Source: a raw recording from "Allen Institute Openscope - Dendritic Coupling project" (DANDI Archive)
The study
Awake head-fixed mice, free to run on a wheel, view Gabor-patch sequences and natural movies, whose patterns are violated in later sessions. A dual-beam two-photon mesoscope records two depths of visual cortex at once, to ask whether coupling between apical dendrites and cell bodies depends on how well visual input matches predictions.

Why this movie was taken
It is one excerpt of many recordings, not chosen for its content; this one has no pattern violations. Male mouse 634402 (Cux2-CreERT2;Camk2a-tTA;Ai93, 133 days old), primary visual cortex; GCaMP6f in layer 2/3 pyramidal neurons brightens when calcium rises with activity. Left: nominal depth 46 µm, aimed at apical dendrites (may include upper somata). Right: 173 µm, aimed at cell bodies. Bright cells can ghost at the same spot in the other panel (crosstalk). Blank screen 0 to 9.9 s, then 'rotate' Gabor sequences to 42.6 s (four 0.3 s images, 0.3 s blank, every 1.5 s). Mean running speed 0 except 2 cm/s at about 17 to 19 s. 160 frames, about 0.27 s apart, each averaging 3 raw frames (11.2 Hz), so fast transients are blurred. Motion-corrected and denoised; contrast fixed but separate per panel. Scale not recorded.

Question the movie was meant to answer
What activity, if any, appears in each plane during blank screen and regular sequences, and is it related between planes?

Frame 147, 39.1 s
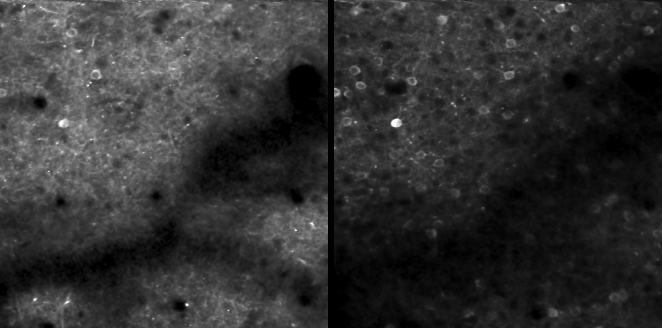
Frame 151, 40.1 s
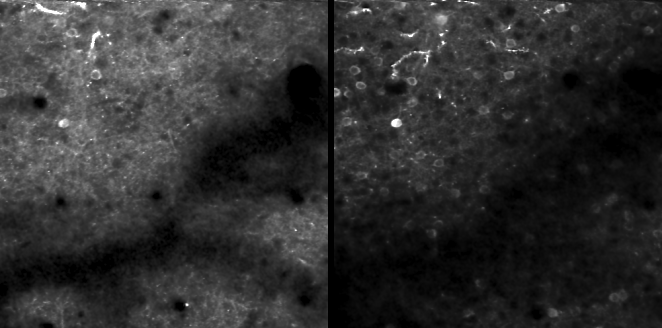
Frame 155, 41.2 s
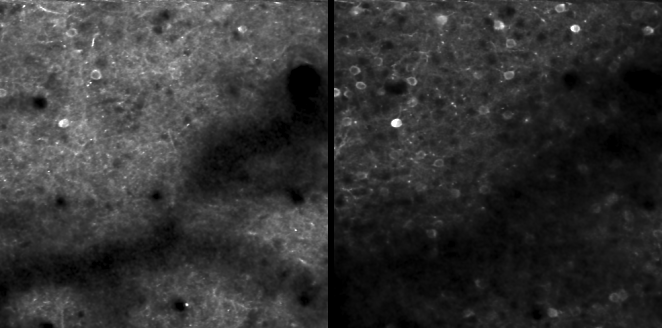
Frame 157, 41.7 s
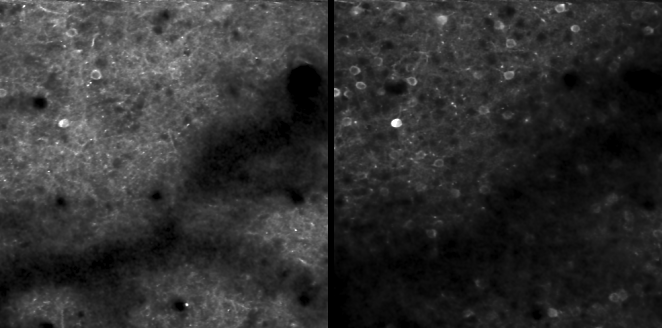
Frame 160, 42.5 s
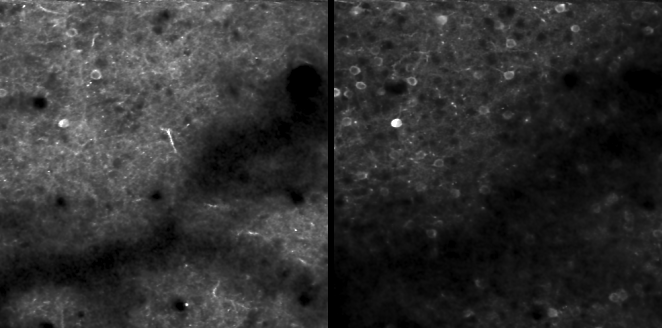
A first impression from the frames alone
One broken arbor lights at both depths, with branches outshining the candidate soma. Seen: at 39.9-40.1 s the thick shallow dendrites and many separate deep segments brighten together, as a smaller set did near 1.9 and 3.2 s. The blurred deep soma rises less and peaks near 40.4 s. Shapes and positions differ between planes, so crosstalk is a poor explanation. Established: backpropagating bursts or dendritic calcium spikes can load a whole arbor. Inference: this is probably one neuron sampled at two depths, and so a direct dendrite-soma coupling case. The weak soma could be out of focus, could lag because it is large, or could belong to a different cell. About 0.27 s sampling cannot order the onsets.

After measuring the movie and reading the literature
One neuron's whole dendritic tree flashes repeatedly
In one mouse, dendrites at two nominal depths of visual cortex about 127 micrometres apart light up together as what is very probably one neuron, and the same pieces flash together in two further recordings, 28 days earlier and 9 days later; the cell body looks dim probably because it is out of focus.

The tests that would settle this, tracing the arbor in a z-stack and timing onsets at full rate, could not be run here. What follows concerns one cell in one mouse.

A layer 2/3 pyramidal neuron spreads basal dendrites around its soma and sends apical branches toward the surface; a burst can load the whole tree with calcium. The first reader proposed that fragments lighting together at 46 and 173 um are one such tree, with branches brighter than the candidate soma. The first claim holds; the second holds only for the late event.

Thick shallow processes, a shallow hook and 13 of 13 deep segments brighten at frames 149-150 and peak at 151. Because the regions were drawn from this event, I tested them on frames 1-140: the planes still correlate at 0.98, against at most 0.30 after time shifting, and 29 displaced copies of the deep mask reach at most 0.32. Of 24 active frames, 22 had both planes above threshold. Deep cells do ghost into the shallow panel, but about 90% of the shallow signal survives subtraction.

The strongest evidence is recurrence. Masks drawn here and merely shifted give r = 0.88 on day 105 and 0.97 on day 142, one event each, and there the branches converge on the blurred soma. One neuron is about 90% likely. Synchronous neighbours remain possible: two other somata were also active in the late event.

The soma's dF/F is 0.69 against 1.2-2.3 in branches, peaking one frame later, and it is also below the branches on the other two days. Yet at the clip's start it was over twice as bright. Its signal is a wide halo, broader than the compact soma at rest, so it is probably out of focus. A dendritic spike that poorly invades the soma is not excluded, and the cause of the events is untested.

Smaller early events were patchier (CV 0.53 and 0.62 against 0.21). But one reached 13 of 13 segments and the other 11 of 13, and residual calcium, indicator nonlinearity and averaging could explain the difference. I give event-specific branch recruitment 12%.

The excerpt is about 1% of the session, so independent firing of the two depths elsewhere is not excluded. The record reports none of this and I found no paper for the dataset. Global events in awake L2/3 neurons are known (Kerlin, PMC6821494), as is two-plane coupling in L5 of V1 and uneven spike-evoked calcium in L2/3 slices. What remains new is only a repeatable example in V1, useful for the dataset's own question.

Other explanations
1. Crosstalk (about 3% for the edge processes): shapes differ and about 90% of the signal survives subtraction. It does make some faint spots, and on day 142 hook and deep pixels correlate at 0.49, so that day's shallow hook is partly mixed.
2. Two or more synchronous neurons (about 7%): for, no tracing, few large events, and two other somata active in the late event. Against, the same pieces co-fire in 3 of 3 sessions, and quiet-period r is 0.84; some of that may be slow shared decay or residual ghosting.
3. Event started in dendrites and poorly invading the soma (about 15% as a contributor): for, soma dF/F below dendrites on days 105 (0.42) and 142 (0.69 against 1.65). Against, blurred dF, smaller surface-to-volume ratio, and a bright soma at frames 1-16.
4. Motion or z-shift: field correlation dips to 0.95 at frame 149 but is 0.99 at 151-152.
5. Patchy early events explained by calcium left from preceding events, GCaMP nonlinearity, averaging or saturation: not excluded and preferred. The segment ranking at frame 152, late in the big event, matches frame 1 at rho 0.84, as expected if slower-decaying segments simply dominate.
6. Processing: denoising was per plane file and could smooth in time, and averaging of 3 frames hides onset order; neither would create matching arbors in three separate sessions. The excerpt covers 480 of 44,122 raw frames, so independent firing of the two planes at other times is not excluded.

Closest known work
Nearest: PMC6821494 (Kerlin 2019, opened): L2/3 motor cortex neurons with GCaMP6f, soma and up to 300 um of dendrite; most events global across soma and imaged arbor, isolated branch events rare. Same: whole-arbor events in awake mice. Differs: area, traced cells, 15 Hz, task. Left as new here: only a V1 example, seen in two simultaneous planes on three days.
PMC6974354 (Francioni 2019, opened): awake V1, L5, near-simultaneous two-plane imaging; tuft events widespread, coupled to soma, attenuation amplitude- and distance-dependent. Differs: L5 apical, GCaMP6s, many cells.
PMC8979587 (opened): L2/3 slices; bAP calcium attenuates with distance and fails in some branches. Differs: slice, evoked spikes.
PMC10192216 (opened): same mouse line, dendrite ROIs tracked over days; soma and dendrite planes not paired.
PMC10860604 (opened): related question and same line; different neurons for soma and dendrites.
PMC10153397 (not opened; abstract opening only): stable apical dendrites across days in CA3.

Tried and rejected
Crosstalk as the source of the shallow processes (rejected). Mask selection as the source of the correlation (rejected by held-out frames and transferred masks). Field motion (rejected). A clean distance rule for branch recruitment (p = 0.12 and 0.02 only). 'The soma is always weaker than the branches' (rejected for frames 1-16). My earlier statements that every active frame involved both planes (it is 22 of 24) and that neighbours were silent (two somata were active) were wrong. Shallow-only template matching on day 105 was not specific (false matches at frames 81 and 156). Stimulus link: early events fall in blank screen, the late one in Gabors; too few to test.

